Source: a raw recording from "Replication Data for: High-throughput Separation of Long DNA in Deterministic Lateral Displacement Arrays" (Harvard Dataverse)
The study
The authors push stained, purified DNA through PDMS micropillar arrays (pitch about 18 µm, gaps 2.8 µm, row shift 1/50) and ask how length, concentration and flow speed affect its sideways position. Objects large enough to be displaced should cross from the sample side towards the opposite side; others follow the flow.

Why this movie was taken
It is one of a series mixing long lambda DNA (48.5 kbp; 3.7, 117 or 230 µg/mL) with short ladder DNA (0.25-10 kbp, 100 µg/mL) at several pressures, viewed at inlet or outlet. Here: 230 µg/mL lambda, 500 mbar, about 3.7 mm/s in the gaps, outlet. No cells. The panels show the same region simultaneously, unregistered: left lambda (YOYO-1), right ladder (YOYO-3); sides, dyes and right-to-left flow are inferred, and bleed-through is uncorrected. Pillars are unstained. Widefield 10x, 1.6 µm/pixel; 220 consecutive frames, 51.7 ms apart, 24.27-35.60 s of a 60 s recording; flow start unknown. With 50 ms exposures, moving DNA is blurred and apparent pattern motion may be aliased. Fixed contrast per panel; brightness is not comparable between panels.

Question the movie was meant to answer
Where across the outlet do the long and short DNA lie at this concentration and pressure, and do their distributions differ or change with time?

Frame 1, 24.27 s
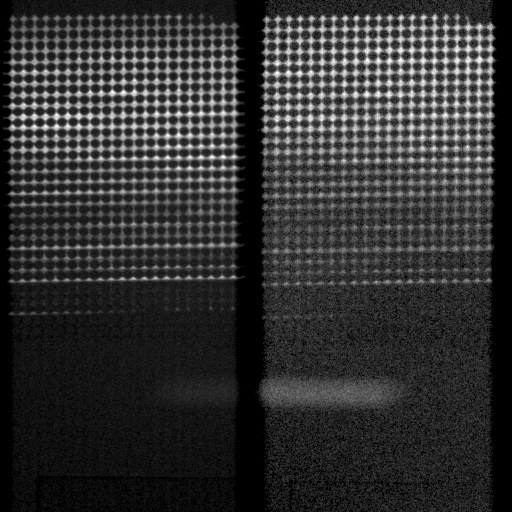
DNA in this array is being sorted by how it moves past pillars. Each pillar row is shifted slightly from the last, so small molecules should weave through with the average flow, while those above a critical size are bumped along the tilted pillar lines. The standard empirical formula puts that size near 0.6 µm (formula in PMC7770818). A relaxed lambda coil should exceed it and most ladder fragments should not, but at 3.7 mm/s lambda is probably strongly stretched, and at 230 µg/mL its coils overlap (overlap near 100 µg/mL in related work, PMC10893274). The experiment asks whether long and short DNA still leave at different lateral positions.

The array is only about 29 rows (0.5 mm) wide, and both DNAs fill it from one wall. Lambda (YOYO-1) spreads about four-fifths of the way across, breaking into concentrated lanes along the pillar lines, then drops sharply, with one faint lane three rows further out and the last two rows empty. Ladder (YOYO-3) is strongest near the wall and fades sooner. If flow is leftward, the lines tilt away from that wall, making it the likely sample side: lambda appears displaced across much of the array and ladder less so. Ladder's weak outer lanes match lambda's, so they could be bleed-through or short DNA carried along. The wide dark region with an unpatterned glow lies beyond the last pillars and is not DNA-free array. One frame cannot show whether this distribution is steady.

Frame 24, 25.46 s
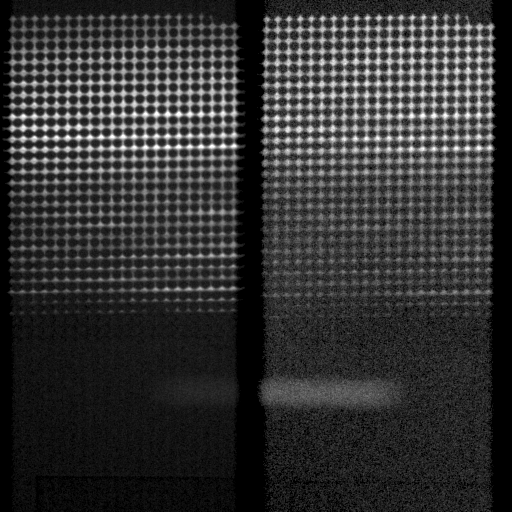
DNA is not leaving in a steady pattern. Individual lanes are rebuilt within a few tenths of a second, while the overall envelope changes little, ending within a few rows of the array's far edge and wavering by a few pillar rows. Lambda's strong single outer lane gives way to several weaker ones, and its most concentrated band now lies further from the wall, with the rows nearest the wall dimmer. This could be a passing fluctuation.

DNA crosses this view in well under a second, so each new lane probably reflects what arrives from upstream. Overlapping lambda coils, stretched at every gap faster than they can relax, may store elastic stress and make the flow uneven. Such waves are known from other concentrated DNA flows in pillar arrays (PMC10893274, PMC10603618), but supply fluctuations could look similar.

Ladder's dense zone also reaches slightly further out, and its bright lanes change in step with lambda's. Shared flow would carry short DNA this way, but bleed-through would look the same. Lambda still extends further at high density.

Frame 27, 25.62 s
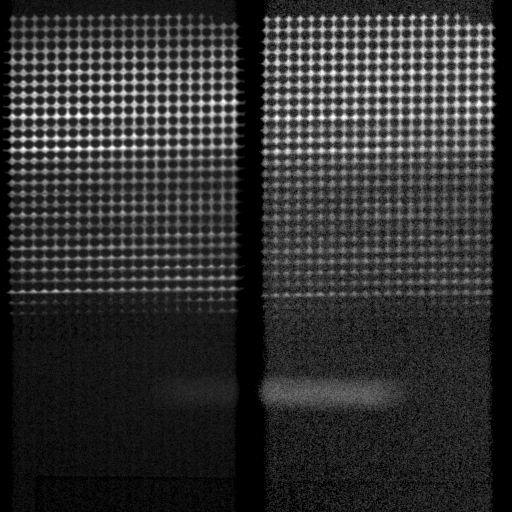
DNA now reveals its direction of travel: dense stretches of lambda (YOYO-1) pass through the pillars lane by lane. The outermost strong lane, at first dense mainly at its right end, fills leftward over the next two frames, then fades from the right. The bright inner lane likewise loses its right half while its left half stays dense. The outer front advances about seven gaps per frame, near 2.4 mm/s, while the inner lane empties at roughly 1.5-1.9 mm/s; both are plausible for DNA carried by the fluid. The slower inner lane would fit DNA-rich fluid being more viscous, though this movie does not measure viscosity. This supports leftward flow, with lanes tilting away from the sample-side wall, and suggests lanes switch mainly because upstream DNA is rearranged, rather than because molecules hop sideways here.

Lambda's densest incoming lane already lies closer to the wall, so the earlier outward shift looks like a passing fluctuation. Ladder (YOYO-3) follows the same sequence; shared flow or bleed-through still fits. Elastic waves could shuffle lanes upstream, but uneven supply remains possible. The outer limit barely moves.

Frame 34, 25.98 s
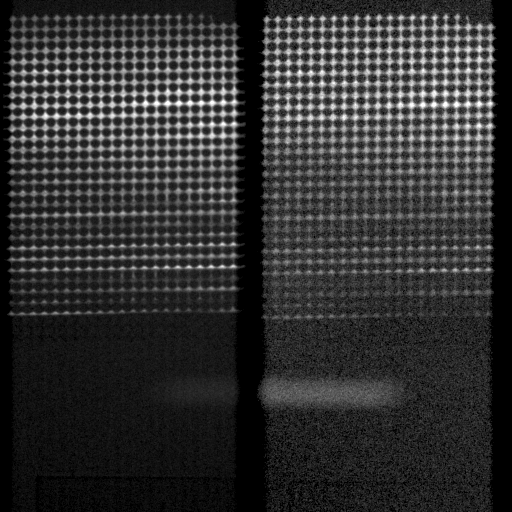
Lambda is now leaving in a different set of lanes, again filled from upstream. The strong outer lane empties from its upstream end, while a lane two rows further out, only faint before, fills from that end. Its front advances roughly 90 µm between consecutive frames, near 1.7 mm/s, which again fits DNA carried leftward by the fluid. The new lane spans the view by 25.82 s and persists to 25.98 s, longer than one crossing, so upstream must keep feeding it.

Lambda's densest band meanwhile moves several rows toward the sample wall. Opposite shifts at the core and edge argue against the whole stream simply swaying sideways, and suggest DNA is being redistributed among lanes upstream. Elastic waves could do this, but patchy supply is not excluded. The outer limit holds, since that last row already carried some lambda.

Ladder's main zone still ends closer to the wall. Its faint outer lanes switch together with lambda's, consistent with bleed-through or shared transport.

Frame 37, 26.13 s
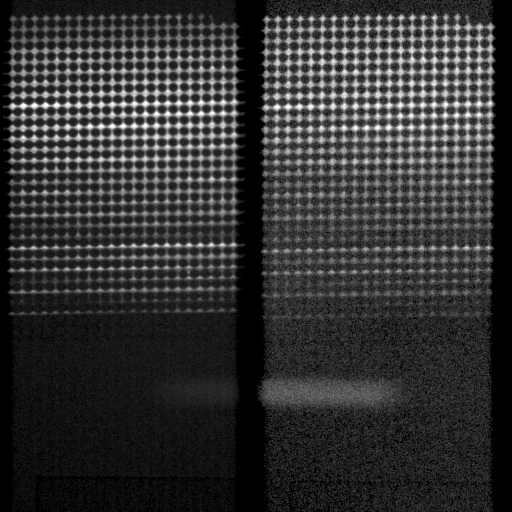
Lambda's redistribution now partly reverses. At the core, a dense stretch enters from upstream about two rows further from the sample wall and fills leftward over the next frames. The closer-to-wall maximum is still being fed, so the dense core broadens rather than simply moving. The new front advances about three to four gaps per frame, roughly 1.2 mm/s, again consistent with DNA carried by the flow. At the edge, lambda shifts the other way: the last lane fades, the strong lane a few rows inside it weakens, and one two rows closer to the wall becomes the strongest. A faint row between the outer lanes also fills from upstream.

Core and edge have therefore approached each other after moving apart, which further weakens the idea of a stream swaying as a whole. This back-and-forth would suit elastic waves upstream that repeatedly squeeze and spread the lanes, but one reversal does not establish a rhythm, and patchy supply remains possible.

Ladder's dense band and outer lanes follow the same sequence, so shared transport and bleed-through are still inseparable. Both overall limits barely change.

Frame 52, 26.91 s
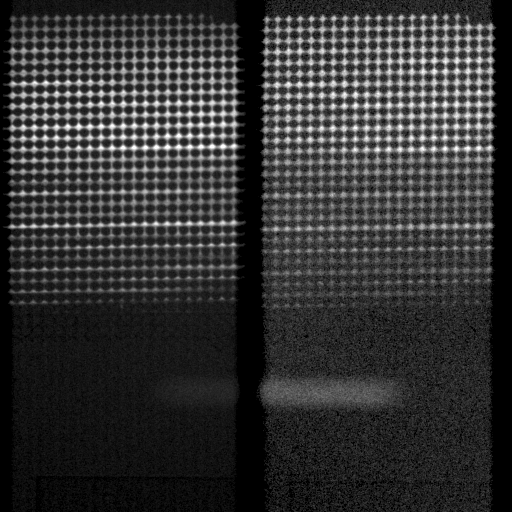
Lambda's edge has now lost one dominant lane and gained another closer to the sample wall. The old lane starts draining from its upstream end by 26.24 s, leaving several weaker lanes sharing the edge for roughly 0.4 s. A dense stretch then enters about two rows further in at 26.75 s and spans the view by 26.91 s. The outermost occupied row also empties, so the limit retreats by one row, although the row just inside it briefly carries a pulse from about 26.55 to 26.86 s. Meanwhile the dense core reaches about two rows further out. This continues the approach of core and edge, again with upstream filling, and fits lanes being squeezed together upstream, perhaps by elastic waves. Patchy supply could do the same.

As the last lane drains, faint streaks cross between pillars, so some lambda may change lanes within this view.

Ladder's dense zone also extends outward, and the new edge lane appears there too, leaving shared transport and bleed-through unresolved.

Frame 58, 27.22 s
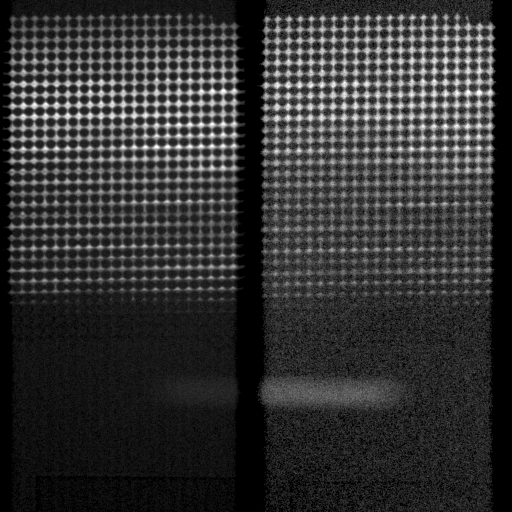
Lambda's edge has again switched from one dominant lane to several weaker ones. The strong lane drains from its upstream end from about 27.06 s and survives only downstream by 27.17 s, so upstream fed it for only a few tenths of a second. By 27.22 s four or so lanes of similar strength share the edge, and the last occupied row stays faint.

At the core, lambda carries two arrangements at once. Downstream, its densest rows lie closer to the wall, while a new dense stretch enters about two rows beyond the previous core limit. Its front advances about five gaps between frames, near 1.7 mm/s, as expected for DNA carried by the fluid. The core therefore continues to spread outward, even as the edge evens out. Repeated concentration and dispersal suits elastic waves upstream, but no regular period is established and patchy supply remains possible.

Ladder's dense zone likewise extends further out upstream than downstream, again consistent with shared transport or bleed-through.

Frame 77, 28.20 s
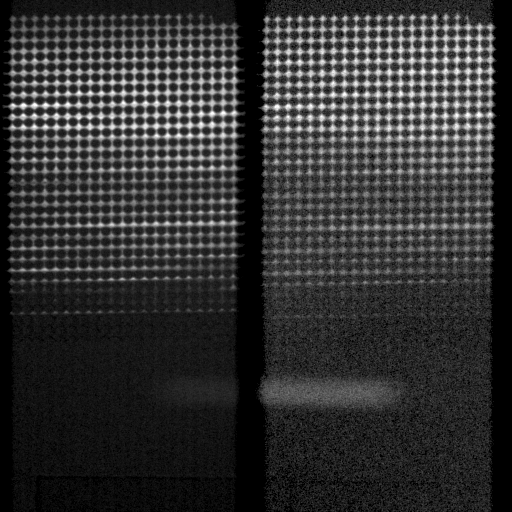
Lambda now reaches one row further from the sample wall, in a thin lane detached from the main stream. DNA first appears in that row at its upstream end at 27.53 s and spans the view by 27.68 s. The lane persists, fading, to 28.20 s, so upstream feeds it for much longer than one crossing. The rows just inside it become depleted from 27.89 s, so the outer lane is not simply the stream's edge spreading smoothly. Probably some lambda was displaced further upstream and then followed its own pillar line.

Lambda's core reaches outward by 27.37 s, retreats by 27.53-27.68 s, extends again at 27.89 s, then ends about three rows closer to the wall. Core and edge have separated again. These repeated excursions resemble the recurrent redistribution expected from elastic waves, but the irregular sampling sets no period and patchy supply remains possible.

Ladder's core retreats too, and a faint copy of the detached lane appears, which bleed-through or entrained short DNA could explain.

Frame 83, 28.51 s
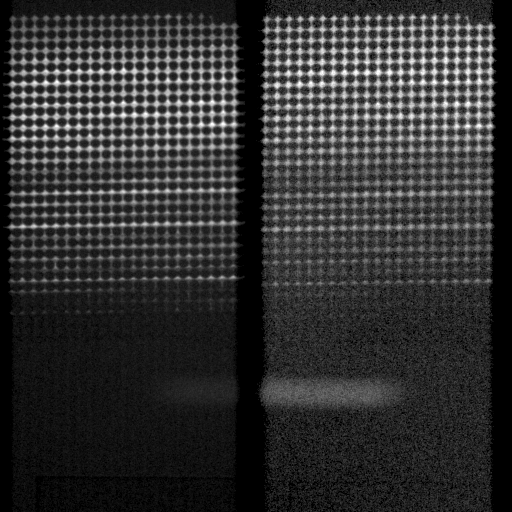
Lambda at the edge now collapses from several moderate lanes into a few dominant ones, and each lane runs on its own timing. The former strong lane near the edge drains from upstream, surviving only downstream at 28.25 s. From 28.31 s the lane just outside it refills from upstream, and it spans the view by about 28.41 s. Further in, a new lane enters at 28.41 s and crosses by 28.51 s, while another three rows outside it stays strong throughout, so upstream feeds it for longer than one crossing. Such independent timing fits redistribution among lanes better than a pulse in total supply, though patchy supply remains possible.

Lambda's core pushes outward upstream near 28.31-28.36 s, then rows just beyond it become depleted, separating core from lanes. In the detached row, a short packet of DNA passes through and leaves only faint remnants, so its feed has become intermittent; the outer limit barely moves.

Ladder shows the same dominant lanes, leaving bleed-through and shared transport unresolved.

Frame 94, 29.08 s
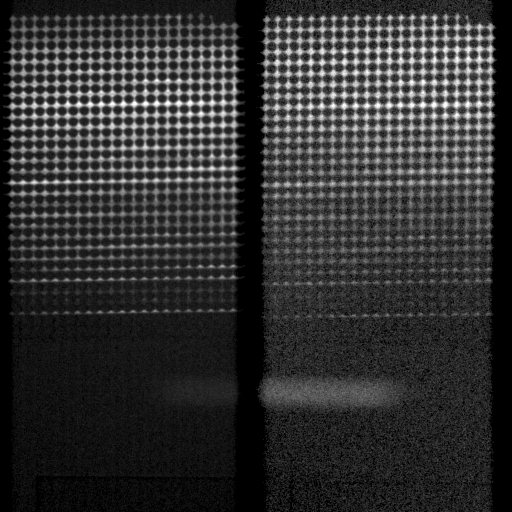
Lambda's stream is being concentrated inward while its detached outermost lane is resupplied. The two dominant lanes are lost: the inner one survives only downstream at 28.62 s, and the other fades by 28.82 s. A short packet then enters between their former positions. Its front advances roughly 140 µm by 28.87 s, about 2.7 mm/s, and by 28.98 s only its tail remains downstream, so upstream fed that row for just a few tenths of a second. By 29.08 s lambda is concentrated in lanes several rows closer to the sample wall, with the newest one again filling from upstream.

Lambda in the outermost row arrives first as separate packets with gaps between them, then as a nearly continuous lane. Another lane about three rows further in persists throughout. Such lane-specific supply again fits redistribution upstream, perhaps by elastic waves, though clumpy DNA could also produce it. The outer limit stays put.

Ladder mirrors the inward lanes and faintly the outermost one, which still fits bleed-through or shared transport.

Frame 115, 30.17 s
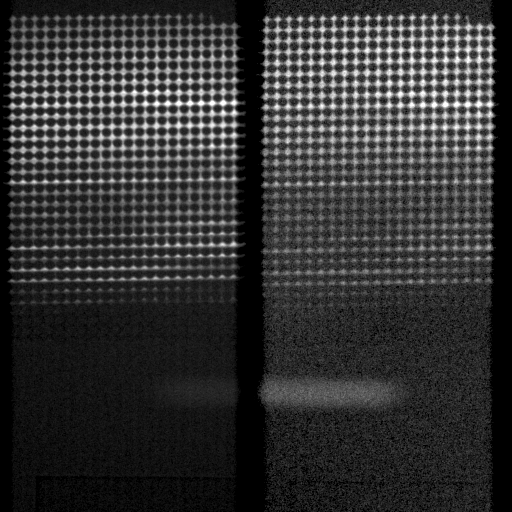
Lambda at the edge is pulled back and then rebuilt as several lanes closer to the sample wall, while its core broadens outward. The detached outermost lane weakens, survives only downstream at 29.81 s and is empty by 29.96 s, so its upstream feed has stopped after roughly two seconds of intermittent supply. The limit therefore retreats about one row.

Lambda between core and edge arrives in short-lived bursts. A dense packet fills the upstream half of one mid-stream lane at 29.24 s and is largely gone by 29.44 s. The same lane is fed again from 29.96 s and spans the view by 30.17 s, with a depleted zone just beyond it. The core's dense band reaches about three rows outward by 29.81 s, yet its densest incoming stretch is back near its old position by 30.17 s. This repeated redistribution still suits upstream elastic waves, but patchy supply remains possible.

Ladder's core also broadens and its detached lane disappears, as bleed-through or shared transport would predict.

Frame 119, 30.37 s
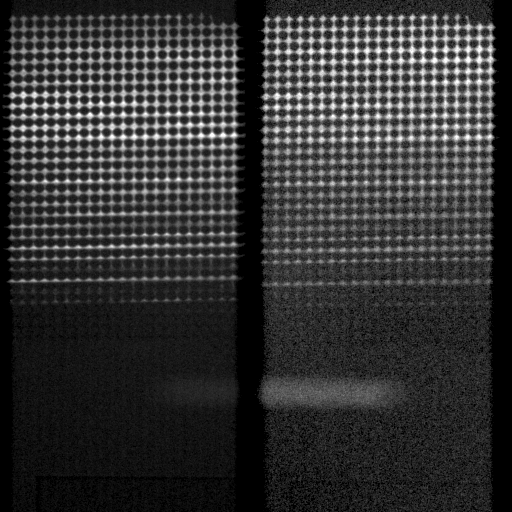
Lambda's core swings outward again, so the inward return at 30.17 s was brief. The former densest stretch passes downstream and survives there at 30.37 s, while new dense DNA enters from 30.22 s and sits about three rows further from the sample wall. A dense packet also enters a mid-stream lane at 30.22 s. Its front advances about six gaps, then three, in successive frames (roughly 1-2 mm/s), and its upstream end has dimmed by 30.32 s. The depleted zone beyond it partly fills with weak lanes.

At the edge, lambda sharpens instead: one lane drains from upstream and is almost empty by 30.37 s. The lane just outside it stands out by contrast, but its own upstream feed is already weakening, while a row near the outer limit is resupplied. Three neighbouring lanes further in stay strong. Faint streaks between pillars in the emptied row hint at some local crossing. Neighbouring lanes filling and emptying simultaneously again favours upstream redistribution, probably elastic, over a uniform supply pulse, though patchy supply remains possible.

Ladder's core shifts outward too, and its edge lanes match lambda's, leaving shared transport and bleed-through unresolved.

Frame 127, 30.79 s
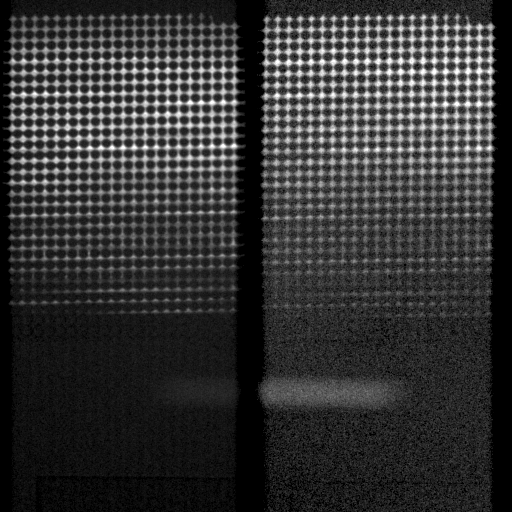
Lambda at the edge is first gathered into three strong neighbouring lanes, then redistributed outward. The isolated outer lane drains from upstream by 30.53 s, while those three lanes, further in, strengthen from the same end. By 30.63 s they are losing their upstream supply, and by 30.74 s most of that concentration has gone. New lanes then enter several rows further out. By 30.79 s the last reaches one row beyond the previous limit, filled only upstream.

At the core, a dense stretch enters about one row beyond the previous densest lane at 30.63 s and advances at roughly 1 mm/s. A mid-stream lane fills from 30.58 s and is still fed. Core and edge thus finish further out together, so this episode alone could reflect a common sideways shift or a supply pulse as well as elastic redistribution. Between them lambda is depleted, with streaks between pillars suggesting some local lane crossing.

Ladder's core broadens and its faint lanes switch similarly, leaving bleed-through and shared transport unresolved.

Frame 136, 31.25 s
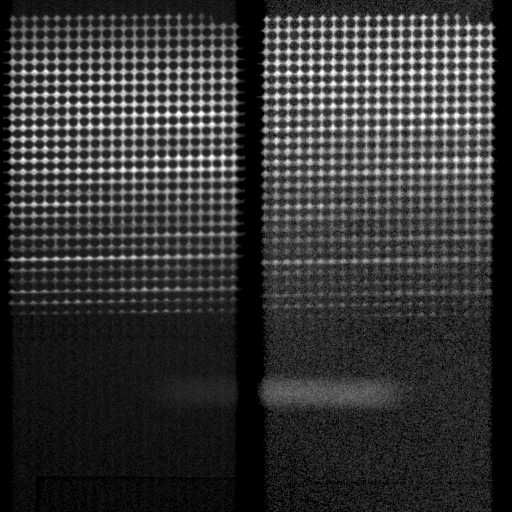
Lambda's core now receives DNA in separate pulses while one edge lane is fed without a break for about a quarter of a second, so lanes only a few rows apart again keep different timing. A dense stretch enters at 31.00 s about one row beyond the previous densest lane, and by 31.20 s its densest part lies downstream. A second stretch in nearly the same rows has filled the upstream half by 31.25 s, leaving the core one to two rows further out. Closer to the edge, the old mid-stream lane drains by 30.94 s and a short packet later crosses nearby; its tail moves about 100 µm between frames, near 1.9 mm/s, as expected for DNA carried by the fluid.

The edge lane strengthens from upstream at 31.00 s and spans the view by about 31.10 s; by 31.25 s its upstream end is beginning to fade. The newly reached outermost row has filled faintly along its length. These mixed timings weaken a common supply pulse, but elastic redistribution and clumpy DNA both fit.

Ladder repeats the core pulse and edge lane, leaving bleed-through and shared transport unresolved.

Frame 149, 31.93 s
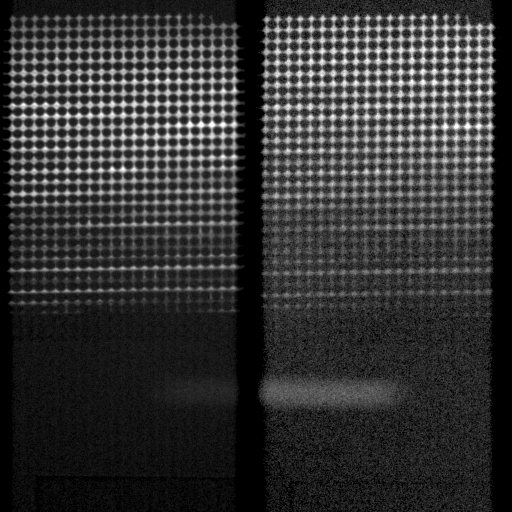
Lambda's edge now hands over from one lane to lanes further out, while its core swings in and out independently. The edge lane that was fading upstream at 31.25 s now drains: only its downstream half remains at 31.36 s, as a lane about three rows further out fills from upstream. That outer lane persists to 31.93 s, joined by a second one two rows closer to the wall, so upstream feeds it for longer than one crossing. The outermost row remains occupied but is faint and patchy.

At the core, the dense pulse passes downstream and the next, at 31.46 s, enters closer to the wall. Density then shifts outward; a packet there advances about three gaps per frame, roughly 1 mm/s, slower than DNA in the outer lanes, perhaps because the denser solution is more viscous. By 31.93 s the densest incoming DNA is again about four rows closer to the wall, while a mid-stream lane fills beyond a depleted zone. Elastic redistribution fits, but clumpy supply remains possible.

Ladder repeats these changes, leaving bleed-through and shared transport unresolved.

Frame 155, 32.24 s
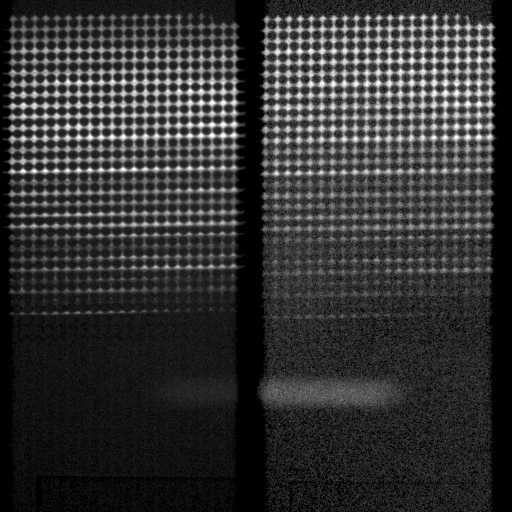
Lambda is being gathered into the middle of the stream as the strong edge lanes lose their supply. A mid-stream row that had carried only a short packet at 31.93 s receives a new dense stretch at 32.03 s. Its front advances about five or six gaps per frame, near 2 mm/s, spans the view by 32.19 s and is still fed, leaving a depleted row just beyond it. Several lanes between this row and the edge then fill from upstream, while the core's densest incoming DNA moves about one row outward.

At the edge, lambda in the outer strong lane drains from upstream by 32.13 s. Yet the previously patchy outermost row fills from 31.98 s and later thins upstream, and a lane further in is restocked by 32.24 s. This staggered supply again fits upstream redistribution, probably elastic, better than one common pulse; clumpy DNA remains possible. The outer limit holds.

Ladder shows the same mid-stream lane distinctly and the outermost one faintly, leaving bleed-through and shared transport unresolved.

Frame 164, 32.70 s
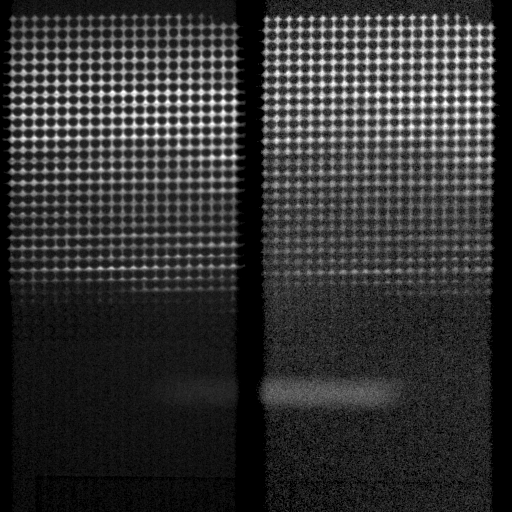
Lambda loses its outermost supply while its strong lanes are replaced by a more even spread. The outermost row, already thinning upstream, survives only downstream at 32.34 s and is nearly empty soon after, so the limit retreats about two rows. A row inside that limit, which had been partly restocked, is meanwhile fed strongly from upstream and spans the view by 32.39 s. It persists through renewed feeding, while the strong lane four rows closer to the wall drains by 32.65 s.

The mid-stream lane also fades, and streaks between pillars there suggest some DNA is crossing rows locally, which would help even out the lanes. The core extends one row outward at 32.39-32.55 s, then its dense DNA falls back. By 32.70 s a new packet occupies only the upstream few gaps about two rows beyond it. This uneven timing still fits upstream elastic redistribution, with clumpy supply possible.

Ladder loses its mid-stream lane and gains the same packet, leaving bleed-through and shared transport unresolved.

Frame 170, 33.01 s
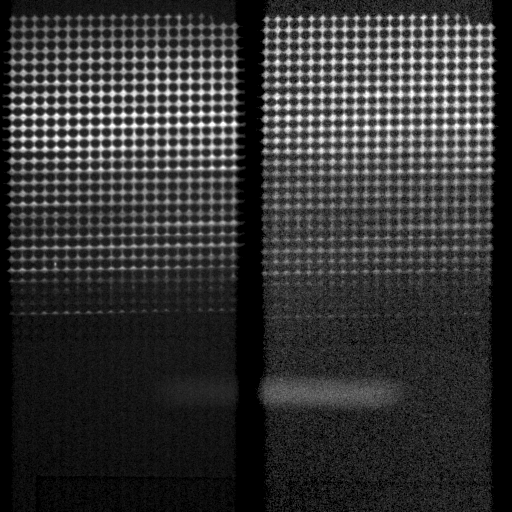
Lambda is resupplied at its far limit while its core spreads outward, leaving a depleted zone near the edge. At 32.75 s DNA enters upstream about two rows beyond the last occupied lane. Its front advances roughly six gaps per frame, near 2 mm/s, and nearly crosses the view by 32.86 s. A second stretch follows from 32.91 s, so this row is fed in pulses. The rows just inside it empty by 33.01 s, leaving a thin detached lane; the retreat at 32.70 s was therefore brief.

At the core, the small packet passes, then denser DNA enters from about 32.81 s and extends the dense zone two to three rows outward upstream by 33.01 s. Opposite changes in neighbouring rows again favour redistribution upstream, perhaps elastic, over a uniform supply pulse; clumpy DNA also fits. A bright speck between lanes stays put over two frames, probably DNA briefly snagged on a pillar.

Ladder's core widens too, with only a faint copy of the detached lane; bleed-through and shared transport remain unresolved.

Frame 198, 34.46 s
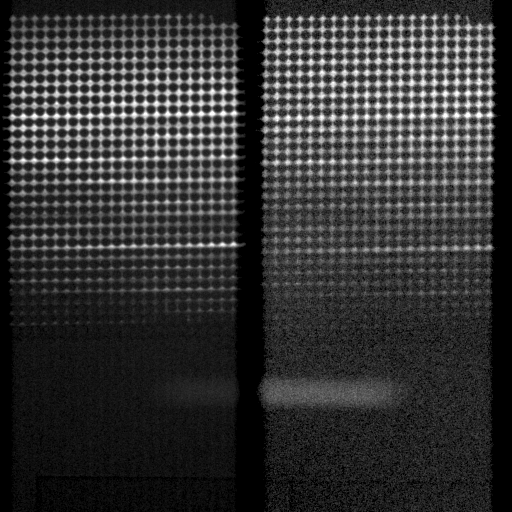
Lambda's core swings inward and back out while its edge reorganises on a different schedule, so the two remain uncoupled. The densest DNA lies nearer the sample wall at 33.48 s, then concentrated lanes reappear several rows further out by 33.74 s and largely persist through 34.20 s. By 34.46 s the core has broken into separate lanes, one just beyond it stronger upstream.

At the edge, the dominant lane of 33.74 s, already weaker upstream, gives way by 34.00 s to one two rows closer to the wall. Upstream still feeds this lane at 34.46 s, much longer than one crossing. The outer limit first retreats about one row. Then a thin, weak stretch enters one row beyond the earlier detached lane at 34.31 s, crosses at about 2 mm/s and is leaving by 34.46 s. It occupies a row only about two rows short of the array's far edge, and its brevity shows how rarely lambda gets that far in this interval. Upstream redistribution, perhaps elastic, still fits, as does clumpy supply.

The suspected snagged DNA is gone by 33.06 s, so any capture was brief. Ladder follows the core swing and copies the dominant edge lane clearly, leaving bleed-through and shared transport unresolved.

